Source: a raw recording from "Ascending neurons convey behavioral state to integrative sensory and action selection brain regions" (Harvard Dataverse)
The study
The authors screen ascending neurons, which run from the fly's ventral nerve cord to the brain, by imaging their axons in the neck connective with two-photon microscopy while the tethered adult female Drosophila behaves on a ball.

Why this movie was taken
It is one of 50 such videos, one per driver line, collected to compare neural activity with behaviour; different lines label different neurons and are not controls for each other. SS51046 split-Gal4 drives OpGCaMP6f (cyan, calcium) and tdTomato (red, activity-independent); whitish means both are bright. Top: side camera, fly facing right, scale unknown. Bottom: simultaneous cross-section of the connective, about 0.14 µm/pixel horizontally, vertical scale unknown. White outlines and magenta numbers (0 and 1) are the authors' axon ROI marks, not fluorescence. The excerpt lasts 9.97 s at 30 frames/s, but the two-photon image updates only about 4.3 times/s; the fastest leg steps are barely resolved. No CO2 puff is recorded. The source is compressed and noisy, not dF/F, so small calcium changes may be hidden. The window was picked automatically from the fluorescence traces.

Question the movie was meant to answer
What does the fly do, and does the fluorescence of the marked axons vary with it?

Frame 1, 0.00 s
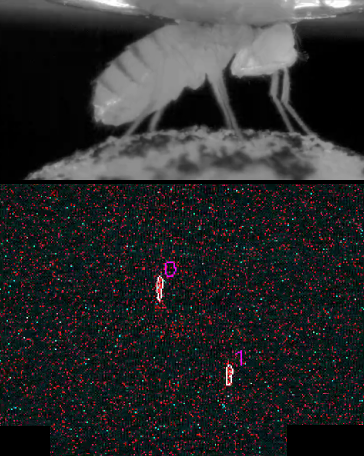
The fly's ventral nerve cord drives the legs and abdomen, and ascending neurons carry reports of what the body is doing up through the neck connective to the brain. SS51046 labels a small set of these cells. The connective is cut in cross-section, so each outlined spot, 0 and 1, is an axon in transit; the two are probably a left-right pair, though one frame cannot prove it. When such an axon fires, voltage-gated channels admit calcium and OpGCaMP6f brightens, whereas tdTomato marks the axon regardless of activity and would reveal tissue movement. The experiment asks whether calcium in these axons follows walking, grooming, rest or some other action. GCaMP decays over hundreds of milliseconds, so it should report bouts of activity rather than single spikes.

At this moment the fly rests its legs on the ball, with front, middle and hind legs all extended down to its surface and none clearly lifted or rubbing. Because the fly is tethered, its legs need not carry its weight; their contact mainly steadies the air-cushioned ball. That posture suits quiet standing, but a single frame cannot exclude a pause between steps. Both axons show tdTomato with almost no OpGCaMP6f above the speckled background, so their calcium is probably low. Photon noise could still hide weak activity, and this frame serves as a provisional baseline.

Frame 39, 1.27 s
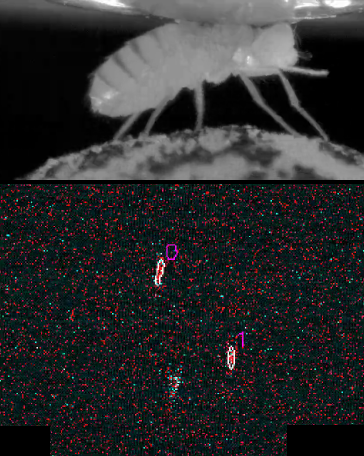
The fly has left quiet standing and begun stepping at about 0.33 s, so motor circuits in the ventral nerve cord are now driving the legs. The middle legs separate first, then both front legs swing out ahead of the head. One front leg comes back to the ball while a middle leg swings forward and plants, and at the end one front leg is still held out. The ball's top first rolls rearward a little, a small forward push. The ball then twists one way and the other by roughly 15–25° at a time, so the legs mostly swing the fly's heading from side to side. This favours walking with turns over grooming, although both front legs reaching out together is unlike a regular tripod gait.

Axons 0 and 1 keep tdTomato but gain no clear OpGCaMP6f, so no strong calcium rise accompanies this onset. Both move together in the section, probably because exertion shifts the connective. An unoutlined spot with both signals appears at movement onset, fades near 1.03 s, then returns. It may be an active neurite, but tissue carried into the imaging plane is at least as plausible.

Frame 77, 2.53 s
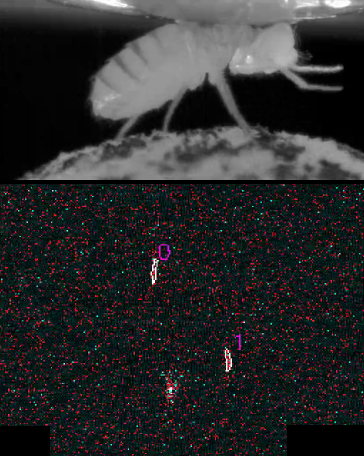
The fly stops walking and shifts its front legs to another action. Until about 1.5 s the middle legs step and the ball keeps twisting beneath them. The ball then only creeps until about 2.1 s and stands still until 2.43 s, though one middle leg still reaches ahead and then draws back. The front legs come down together, one lifts, and at 2.43 s the other follows, so that by 2.53 s both are stretched ahead in parallel while the middle and hind legs stay on the ball. As the second front leg leaves, the ball begins to twist again, so the rear legs are already moving it. That division of labour could resemble the start of foreleg grooming, but the tips are apart and no rubbing is visible, so reaching, or an exaggerated first step, is more likely.

Axons 0 and 1 show no clear OpGCaMP6f rise, so neither stepping nor front-leg lifting goes with strong calcium entry here. Both dip together and return. The unoutlined spot is lost at the dip and comes back faintly in both signals from 1.73 s, then strongly by 2.43 s. Because tdTomato does not report calcium, this favours the connective shifting through the imaging plane, although activity in that spot is not excluded.

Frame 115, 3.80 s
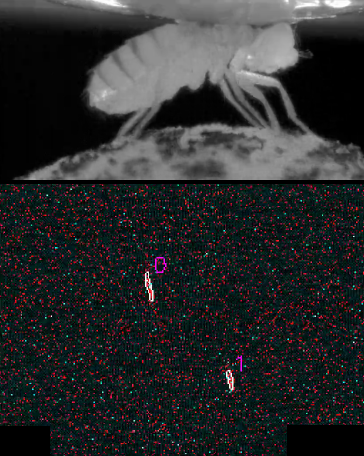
The fly returns to active leg work rather than settling into grooming. The front legs take turns, one planted while the other reaches, with both out together again near 3.33–3.37 s, while the middle and hind legs reposition beneath the body. From about 2.7 to 3.6 s the top of the ball rolls slowly rearward by some 20°, as in a slow, uneven forward walk. From 3.63 s the fly swings abruptly into a turn: the near face of the ball sweeps rearward at more than 200° per second with almost no forward roll, so the fly is rotating away from the side facing the camera. By 3.80 s the front legs are down and the middle legs have swung well forward. No rubbing appears, so the earlier suggestion of foreleg grooming is weakened; the lifted legs were more probably searching or taking uncoordinated steps.

Axons 0 and 1 keep tdTomato without a sustained OpGCaMP6f rise, so neither the forward walk nor the start of the turn brings a detectable calcium increase. Both shift and tilt together at 3.37–3.60 s, just as the unoutlined spot loses both signals. That coincidence strengthens the case that the connective moved through the imaging plane.

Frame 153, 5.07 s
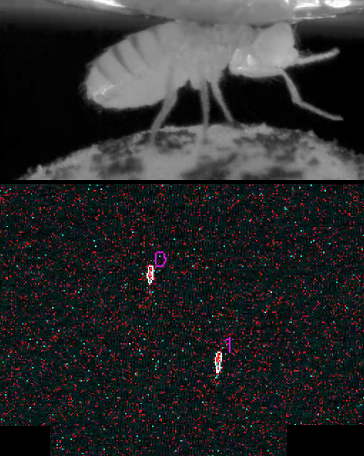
The fly now turns rapidly from side to side instead of walking steadily. It carries the turn on to about 4.1 s, then reverses through nearly 50° by 4.37 s, peaking near 300° per second, and swings back again more slowly. Turning legs drag one flank of the ball rearward, then headward, which is why its pattern runs away and returns. Meanwhile the abdomen, which had begun to rise, reaches its highest posture, its tip lifted by almost a tenth of the body length since the start.

From 4.23 s the front legs again reach ahead and the hind legs extend far back. A hind leg lifts along the abdomen at 4.60–4.63 s, and one does so again at 4.87 s. Each time it replants within about 70 ms and never strokes, so these are probably large swing phases rather than abdominal grooming. By 5.07 s both front legs are off the ball, leaving the middle and hind legs in contact.

Axons 0 and 1 keep tdTomato. A little OpGCaMP6f appears at and below axon 1's lower edge at 5.07 s, but it barely exceeds the speckle and is not yet evidence of firing. The unoutlined spot is back with both signals at 4.07–4.43 s and gone from 4.53 s, again fitting tissue movement.

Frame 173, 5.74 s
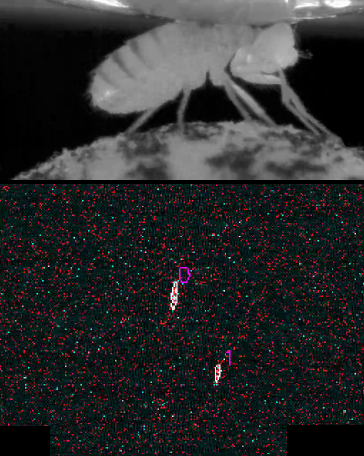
The fly brings its front legs back to the ball and, after one short forward push, drives the ball in reverse in a brief backward step. Both front legs first reach ahead in parallel. One plants by 5.30 s, while the other touches down near 5.40 s, lifts again and lands by 5.74 s. The middle legs swing forward one after the other. The top of the ball rolls rearward until about 5.2 s, then headward by roughly 12° by 5.74 s; such headward rotation is the sign of backward walking on a ball (PMC6197219). The abdomen is held high until about 5.4 s and then starts to sink. The forelegs never rub, so grooming remains unsupported.

Axon 1 gains no sustained OpGCaMP6f, and the hint below it does not build. Axon 0's outline holds slightly more OpGCaMP6f from 5.23 s with no change in tdTomato, but spill from the outline and photon noise are almost as large. The unoutlined spot returns at 5.50–5.64 s, with OpGCaMP6f about as strong as tdTomato, then vanishes. By 5.74 s, axon 0 appears about 3 µm nearer axon 1, which moves much less sideways. A coronal scan is built up depth by depth, so a connective moving during the scan would look sheared in this way; true twisting or squeezing is also possible.

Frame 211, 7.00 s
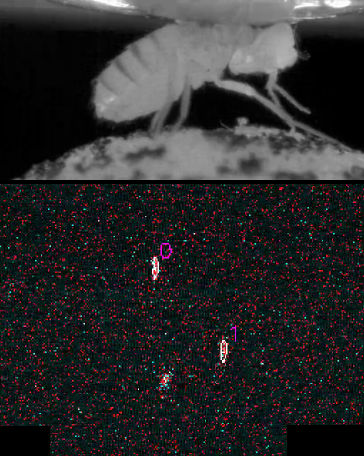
The fly now makes the largest manoeuvre so far, spinning through roughly 170° between about 5.74 and 6.57 s while still stepping slightly backward. The two parts show differently on the ball: its near face sweeps rearward, at up to about 400° per second, while its top drifts headward by only some 12°. The fly therefore rotates away from the side facing the camera, much further than it retreats. Planted near-side feet are carried rearward, and by the end the middle leg reaches far forward while the hind legs stand beneath the lowering abdomen. The ball then brakes, swings back a few degrees and is still by 6.8 s. The front legs lift, are held out together near 6.85 s and come down in turn without rubbing, so this is probably reaching or searching.

Axons 0 and 1 retain tdTomato, and neither shows a striking OpGCaMP6f rise. Axon 0 nevertheless stays slightly OpGCaMP6f-richer than its usual level until about 6.9 s, most so near 5.94 s, with tdTomato unchanged. That may be weak turning- or effort-related calcium, but it lies close to the noise. The pair, too close at 5.74 s, looks too far apart at 5.94 s and is near its usual spacing by 6.17 s, during the turn. Opposite errors in successive scans suit tissue moving while each scan is drawn. The unoutlined spot is present at 6.17–6.57 s, lost in the next scan and back from 6.87 s, both signals together, so it follows tissue position better than leg action.

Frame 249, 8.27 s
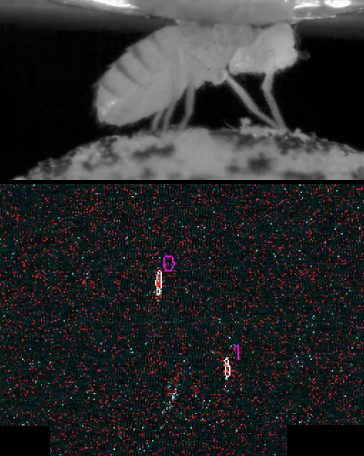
The fly settles into a braced pause, then resets its stance. For about a second a middle leg stays stretched far forward and the hind legs stay planted. One raised front leg lowers, lifts again near 7.44 s and is down by about 7.84 s, without rubbing. The ball stays still throughout, so this is held posture rather than walking, while the abdomen sinks slowly toward its starting level. Between 8.07 and 8.27 s the far-forward stance collapses: the legs ahead of the thorax draw in under the head, an extra leg, probably a middle leg swung back, now stands near the hind pair, and the ball shifts slightly headward.

Axons 0 and 1 keep tdTomato without a sustained OpGCaMP6f rise. During the pause axon 0's outline is back to little OpGCaMP6f; in the two scans around the reset it holds slightly more, but two noisy scans cannot establish a response. The pair drifts steadily together, probably as the connective relaxes or shifts. The unoutlined neurite drifts along and remains visible, so displacement within the section alone does not explain its earlier disappearances; motion through the plane still might. It looks OpGCaMP6f-rich at 7.44–7.64 s and 8.27 s, leaving calcium activity possible, though photon noise is large.

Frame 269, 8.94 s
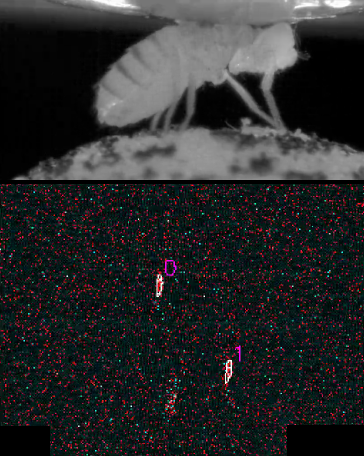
The fly now holds truly still: all the visible legs stay planted in the stance they reached at 8.27 s, and from about 8.33 s the ball's pattern does not move. Standing is still active, because in flies tonic motor output and leg proprioceptive feedback maintain posture, but no step, rub or reach interrupts it. This is the clearest rest in the excerpt so far.

Axons 0 and 1 keep tdTomato without a distinct OpGCaMP6f rise. Axon 0 sits a little below its level during the large turn, and axon 1 looks much as it did during walking. They drift only slightly, and together, which fits a connective no longer strained by leg effort.

The unoutlined neurite looks OpGCaMP6f-rich until 8.37 s, then shows more tdTomato alongside OpGCaMP6f from 8.50 s. A calcium decay after the stance reset could lower OpGCaMP6f, but would not raise tdTomato. A small shift through the imaging plane or photon noise is therefore likelier, which weakens the last note's hint of calcium activity there, without excluding it.

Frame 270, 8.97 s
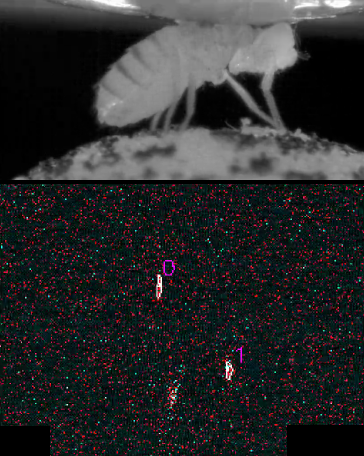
The fly keeps standing, with every visible leg and the ball unchanged. Only about 30 ms separates the two views, too short to judge a change in behaviour, but the two-photon image has refreshed, giving one more independent sample of the axons at rest.

Axons 0 and 1 again show tdTomato inside their outlines and no distinct OpGCaMP6f, so their calcium remains low or below what this noisy image can reveal. Their outlines change shape slightly, which probably reflects the segmentation of a few noisy pixels rather than swelling or movement of the axons.

The unoutlined neurite still carries both signals and sits only marginally higher in the section. Its persistence while the fly stands still shows that it does not need ongoing leg movement to be visible, consistent with its staying in the imaging plane when the connective is steady. Resting calcium or low tonic firing could both supply its OpGCaMP6f, and this sample cannot separate them.

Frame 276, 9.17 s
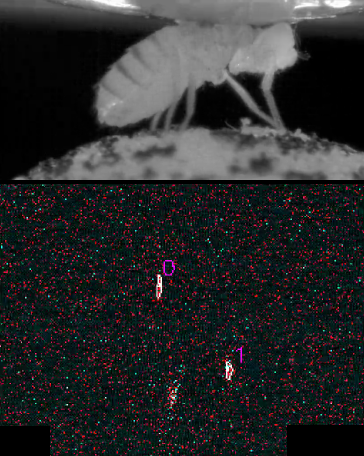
The fly stays at rest: all visible legs keep their footholds and the ball's pattern does not shift, so standing has now lasted close to a second since the stance reset. Leg motor neurons probably continue to hold the joints with steady tone, while leg proprioceptors could still be sending posture signals toward the brain.

The axons offer no new evidence on that point. The two-photon image, down to its individual noise pixels, is the one already seen at 8.97 s, held until the next scan, so the unchanged axons 0 and 1 and the still-visible unoutlined neurite cannot be counted as a further sample of stable calcium. The comparison therefore stands as before: neither marked axon shows a distinct OpGCaMP6f rise at rest or during walking, and a small or brief change could still be missed.

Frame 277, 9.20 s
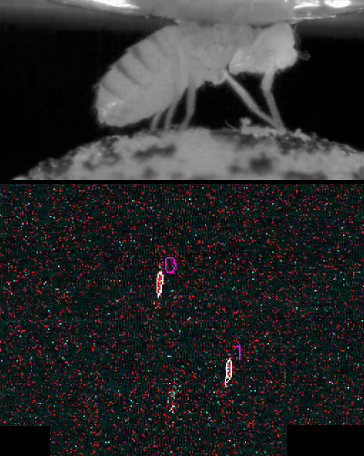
The fly goes on standing, with every foothold and the ball's pattern unchanged, but the connective has been scanned again, giving a new sample of the axons at rest. Axon 0 contains tdTomato and almost no OpGCaMP6f. Axon 1 contains tdTomato with some OpGCaMP6f pixels, more than in the preceding rest scans, but in one scan and over a handful of pixels, so neither axon shows convincing calcium entry while the legs hold posture.

The unoutlined neurite is sparser in both signals than in the preceding scan, although no leg has moved. A fall in calcium alone would dim OpGCaMP6f and spare tdTomato, so a slight shift out of the imaging plane or photon noise is likelier. Internal movements, such as those of the gut or neck muscles, could probably shift the tissue without showing in the legs. The earlier idea that this neurite stays steadily in view when the fly is still is therefore weakened, though one scan cannot overturn it.

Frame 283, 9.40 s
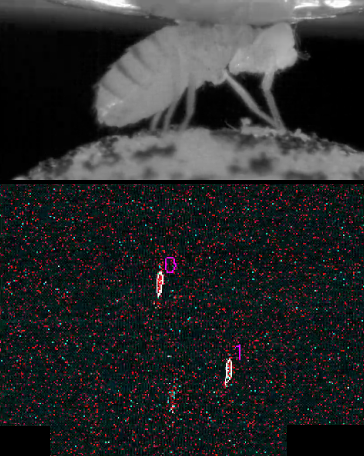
The fly keeps standing, with all visible legs on the same footholds and the ball still, so this rest has now lasted just over a second. The abdomen and head also hold their posture, with no visible abdominal bending or grooming that might engage these neurons.

Axons 0 and 1 and the unoutlined neurite give no new sample, because the two-photon image is still the 9.20 s scan. That scan came about 0.9 s after the stance reset, probably long enough for most OpGCaMP6f signal left from a brief movement to decay, so it should be close to a true resting level. By that measure axon 0 is lower at rest than during the large turn, though only slightly, while axon 1 shows no such fall. Any movement-related calcium in these axons is thus small in this noisy image. They may respond more strongly to an action or stimulus absent from this excerpt, but that is a guess.

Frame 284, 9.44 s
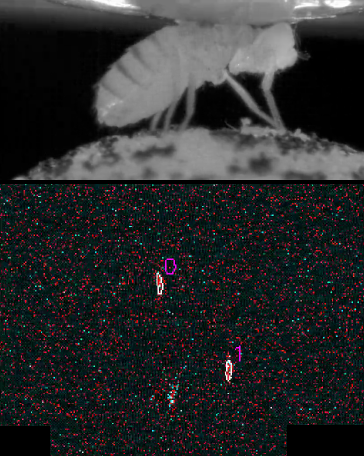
The fly is still standing, with its legs, abdomen and ball unchanged, but a new scan of the connective gives another sample of the axons at rest. Axons 0 and 1 contain tdTomato without distinct OpGCaMP6f. The few OpGCaMP6f pixels in axon 1 at 9.20 s have not built up, so they were probably photon noise rather than the start of calcium entry.

The unoutlined neurite is denser again, with OpGCaMP6f and some tdTomato packed into a slightly higher, tilted streak. Because it recovers within one scan while no leg moves, its thinning at 9.20 s was probably noise or a small tissue shift, and my doubt about its staying in view at rest was too strong. Its OpGCaMP6f looks prominent, so a brief calcium rise remains possible. If it is real, it is not tied to any visible action, and spontaneous or tonic firing would be a guess.

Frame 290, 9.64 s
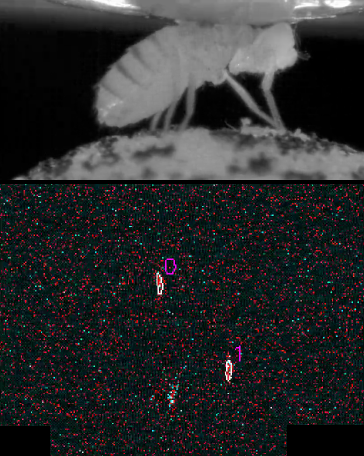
The fly keeps standing, with all visible legs on the same footholds and the ball motionless, so the rest has now lasted almost 1.4 s since the stance reset. The steady contact of the legs probably holds the air-cushioned ball in place, with modest motor tone and perhaps passive joint stiffness fixing the joints. Either could keep load and position sensors in the legs active without any visible movement.

Axons 0 and 1 and the unoutlined neurite offer no new evidence, because the two-photon image is still the 9.44 s scan. The OpGCaMP6f-rich look of that neurite therefore still rests on a single scan and cannot be read as sustained calcium; a further scan during this same rest would be needed to tell a brief rise from noise.

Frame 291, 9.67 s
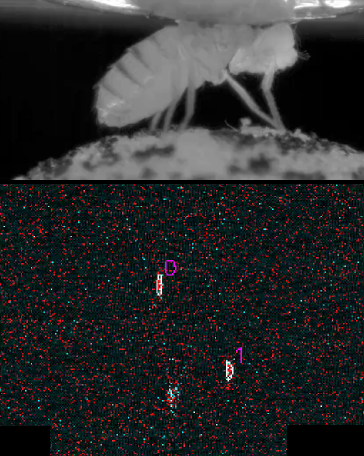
The fly keeps standing, with legs, abdomen and ball unchanged, and the connective has been scanned again during the same rest. Axons 0 and 1 still contain tdTomato without distinct OpGCaMP6f, so they show no detectable calcium entry while posture is held.

The unoutlined neurite remains OpGCaMP6f-bright, but tdTomato is now denser within it and the spot is broader. A calcium rise would not raise tdTomato, so more of the neurite has probably entered the imaging plane, or photon noise differs. This scan therefore does not support a brief calcium rise at 9.44 s, though it does show that the neurite's OpGCaMP6f was not a single-scan accident.

That neurite consistently carries more OpGCaMP6f relative to tdTomato than the marked axons. It may hold higher resting calcium through tonic firing, or simply express the two reporters in a different ratio; rest alone cannot separate these.

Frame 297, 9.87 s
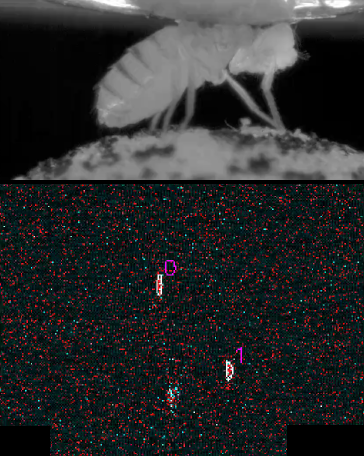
The fly keeps standing: all visible legs hold the same footholds, the abdomen and head do not move, and the ball stays still, so the rest has now lasted about 1.6 s since the stance reset. Nothing suggests that the leg circuits are preparing a step, although motor neuron activity could change before any leg moves and this view would not show it.

Axons 0 and 1 and the unoutlined neurite give no new sample, because the two-photon image is still the 9.67 s scan. Low OpGCaMP6f in the marked axons therefore remains the latest reading at rest, not a newly confirmed one. The unoutlined neurite's balance of OpGCaMP6f to tdTomato has varied from scan to scan during this rest, including a shift toward tdTomato at 8.50 s, yet it has stayed above that of the marked axons. Its possible tonic firing is still only a guess, since a different reporter ratio would look the same.

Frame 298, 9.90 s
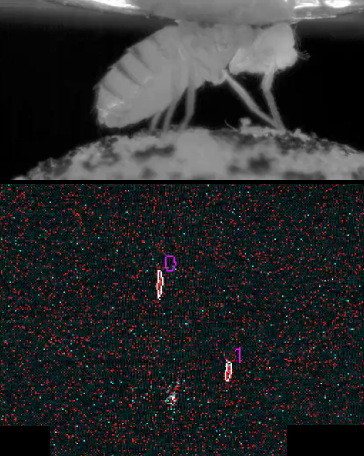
The fly keeps standing, with legs, abdomen and ball unchanged, and a fresh scan samples the axons about 1.6 s after the stance reset. Axons 0 and 1 contain tdTomato without distinct OpGCaMP6f, so calcium shows no detectable rise late in the rest. Axon 0's outline is longer, but no matching OpGCaMP6f fills it, so this is probably segmentation of noisy pixels rather than a response.

The unoutlined neurite is more compact, with both signals overlapping in its core and a few tdTomato pixels trailing above. Its balance of OpGCaMP6f to tdTomato is nearly that of the previous scan, which gives no support for a calcium rise.

In this excerpt, then, the fly steps irregularly, turns repeatedly and once through about 170°, walks briefly backward and rests. Axon 1 shows no clear calcium change with any of these, and axon 0 at most a slight one around the backward step and the large turn. That does not show the neurons are silent: weak responses could be hidden, and their effective drive may be absent here.

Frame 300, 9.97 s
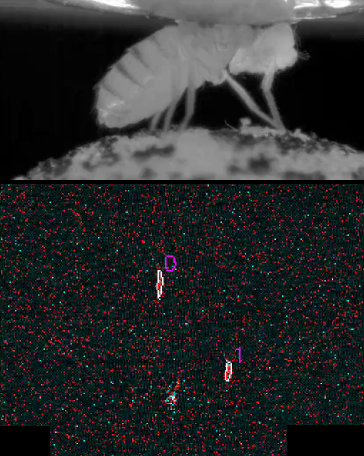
The fly ends the excerpt still standing, about 1.7 s after the stance reset, with legs, abdomen and ball unchanged. Steady motor tone and passive joint stiffness probably still hold the legs in place.

Axons 0 and 1 and the unoutlined neurite give no new sample, because the two-photon image is still the 9.90 s scan. The resting comparison therefore ends there: the marked axons contain tdTomato without distinct OpGCaMP6f, axon 1 much as during stepping and turning, axon 0 slightly below its level during the backward step and the large turn.

Weak or brief calcium entry remains possible, since the outlines hide part of each axon and the image is not dF/F. The window was also chosen from the fluorescence traces, so those traces may hold changes that cannot be seen here, whether from calcium or from tissue movement. Testing a link to behaviour would need those traces, corrected for movement, across many bouts of turning, walking and rest.

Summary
The fly's ventral nerve cord drives the legs, and ascending axons carry body-state reports through the neck to the brain. In axons 0 and 1, OpGCaMP6f would report calcium entry, while tdTomato reports presence and position. The fly stands until about 0.33 s, steps irregularly while swinging its heading from side to side, pauses near 2.1–2.4 s and stretches its front legs ahead at 2.53 s without rubbing them. It walks slowly forward to about 3.6 s, then turns rapidly one way and back, up to about 300° per second, with its abdomen raised highest at about 4.2–5.4 s. It steps backward from about 5.2 s and, from 5.74 to 6.57 s, spins through roughly 170°. A braced pause follows until the stance resets at 8.07–8.27 s, and its legs then stay planted to 9.97 s. Both axons keep tdTomato without a large OpGCaMP6f rise. Their positions shift by micrometres during leg work and hold steady at rest. A third, unoutlined neurite comes and goes.

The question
The movie answers this partly. The fly stands, steps, turns, walks backward and rests; clear grooming never appears. Neither marked axon's OpGCaMP6f varies strikingly with these actions, whereas active axons in another line of the same study visibly fill their outlines with OpGCaMP6f. Axon 1 shows no reliable change. Axon 0 averages slightly more OpGCaMP6f from about 5.0 to 6.9 s, around the backward step and the large turn, than at rest, with tdTomato unchanged. This is weak evidence, because outline spill and noise are nearly as large and the interval was picked after looking. Large, sustained calcium changes are therefore unlikely, but weak or brief ones could be missed: the image is slow, not dF/F, and the outlines cover part of each small axon. One short excerpt cannot show that the neurons ignore behaviour, nor what does drive them.

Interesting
1. The axons' apparent spacing changes around the turn. They lie about a third closer horizontally at 5.74 s than at 0.00 s, about a fifth further apart at 5.94 s, and near normal by 6.17 s, as the abdomen lowers. Large tissue deformations are known in this preparation (PMC6197219), but coronal scans are drawn depth by depth, so opposite errors in successive scans suit movement during scanning at least as well as squeezing or twisting. Faster volumetric tdTomato imaging would separate these.

2. Axon 0 may carry a weak signal linked to turning, backward stepping or effort. Confidence is low: its level does not follow turning speed or direction reliably across the excerpt. Motion-corrected OpGCaMP6f-to-tdTomato ratios over many left and right turns, compared between the two axons, could test this.

3. The unoutlined neurite is absent at 0.00 s but visible at 8.97–9.97 s, although the marked axons sit in nearly the same places. Both its signals vanish and return together, so motion through the plane is likelier than calcium alone; I am moderately confident. It carries more OpGCaMP6f relative to tdTomato than the marked axons, which may mean tonic calcium or only a different reporter ratio. Volumetric two-channel imaging, a calcium-insensitive green control and single-cell labelling could test this.

